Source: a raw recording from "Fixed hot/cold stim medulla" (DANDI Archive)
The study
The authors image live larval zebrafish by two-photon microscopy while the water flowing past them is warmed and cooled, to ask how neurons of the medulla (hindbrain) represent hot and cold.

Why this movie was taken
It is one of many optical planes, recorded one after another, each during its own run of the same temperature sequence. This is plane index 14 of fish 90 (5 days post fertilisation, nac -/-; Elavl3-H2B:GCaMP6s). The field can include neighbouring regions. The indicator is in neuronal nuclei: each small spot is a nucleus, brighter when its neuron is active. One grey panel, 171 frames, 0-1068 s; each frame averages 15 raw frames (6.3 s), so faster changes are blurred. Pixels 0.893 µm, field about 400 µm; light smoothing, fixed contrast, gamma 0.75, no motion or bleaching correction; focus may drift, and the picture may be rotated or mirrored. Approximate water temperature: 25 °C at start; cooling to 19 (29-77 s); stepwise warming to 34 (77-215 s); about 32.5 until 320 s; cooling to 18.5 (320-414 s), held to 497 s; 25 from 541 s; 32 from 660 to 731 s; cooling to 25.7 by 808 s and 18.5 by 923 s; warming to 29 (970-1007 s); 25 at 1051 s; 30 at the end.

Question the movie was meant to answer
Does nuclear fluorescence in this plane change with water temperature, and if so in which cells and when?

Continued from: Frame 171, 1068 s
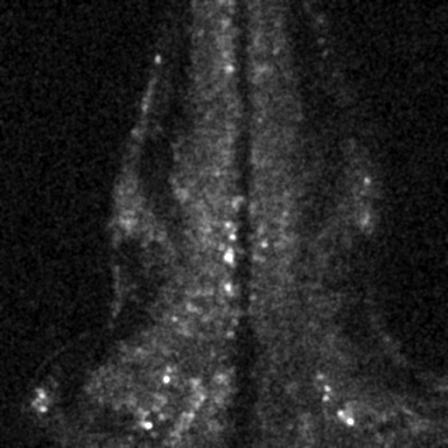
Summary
In larval zebrafish, thermosensory neurons pass warming and cooling signals to hindbrain circuits that adjust swimming. Here nuclear calcium reports spiking slowly. At 25 °C (0 s) few hindbrain neurons stood out. A few broad-region nuclei brightened near the first cold minimum (69-88 s), and other cells after return to 25 °C (113-138 s). Activity rose once water passed 30 °C (163-188 s) and jumped toward 34 °C (207-226 s), when a lateral broad-region cluster lit up, then declined during the hold. Left and right midline groups and oblique bands then alternated (245-333 s). Cooling quietened the tissue; 496 s was among the quietest views. Rewarming to 25 °C brought bilateral brightening (540-590 s), and 32 °C renewed activity (641-660 s). Neurons blurred at 672 s, probably because the larva moved; many were bright at 678 s, and the lateral cluster faded again by 735 s. By 829 s the tissue was quiet near 25 °C. The cold-related nuclei returned near 930 s and the rewarming cells at 1005-1043 s. Tissue displacement recurred throughout, so part of this cycle is probably a change of depth.

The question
Yes at the population level, with caution for single cells. Relative to the start, brain fluorescence was about 1.75-fold near 34 °C and 0.87-fold in the long cold. History matters too: at 25 °C it was 1.3-fold after rewarming from cold but 0.9-fold after cooling from heat. Best heat candidates are the lateral broad-region cluster and oblique band, which rose in both heat periods and then waned. Best rewarming candidates are a lateral-strip set, which lit in full at 547-559 and 1005 s and in part at 119-138 s. Best cooling candidates are two broad-region nuclei: one peaked near 75, 400 and 930 s and quickly faded; the other also peaked near 829 s, at 25 °C. They were bright near the cold minima in the neighbouring plane of this fish too. The large midline nucleus was lost in both long cold holds. Two other larvae, imaged at another plane, brightened in cold rather than heat, so the heat rise cannot be generalised. Depth, movement and a single animal still limit firm tuning.

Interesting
1. Left and right hindbrain alternate during heat, with opposite oblique bands anticorrelated (r about -0.6) while the lateral strips hold their form. Turning circuits alternate faster in warm water [PMC10171858], so this could be one, though its identity is unknown. Confidence in alternation is moderate. Test with faster imaging and tail or motor-nerve recording.

2. The tissue moves reversibly along the body axis with temperature, about 5 µm between 270 and 496 s, and similar movement occurs in other runs and fish. Thermal expansion of the mount or optics is likelier than one animal's muscle tone. Confidence in the shift is high, in its cause low. Test with a calcium-insensitive nuclear marker, beads and volumetric imaging.

3. More nuclei look bright on one side, but they did so from the start, and the fractional rise in heat is nearly equal (1.8- and 1.7-fold). A tilted plane or uneven expression may explain much of it. Confidence in a biological asymmetry is low. Test by imaging both sides in depth.

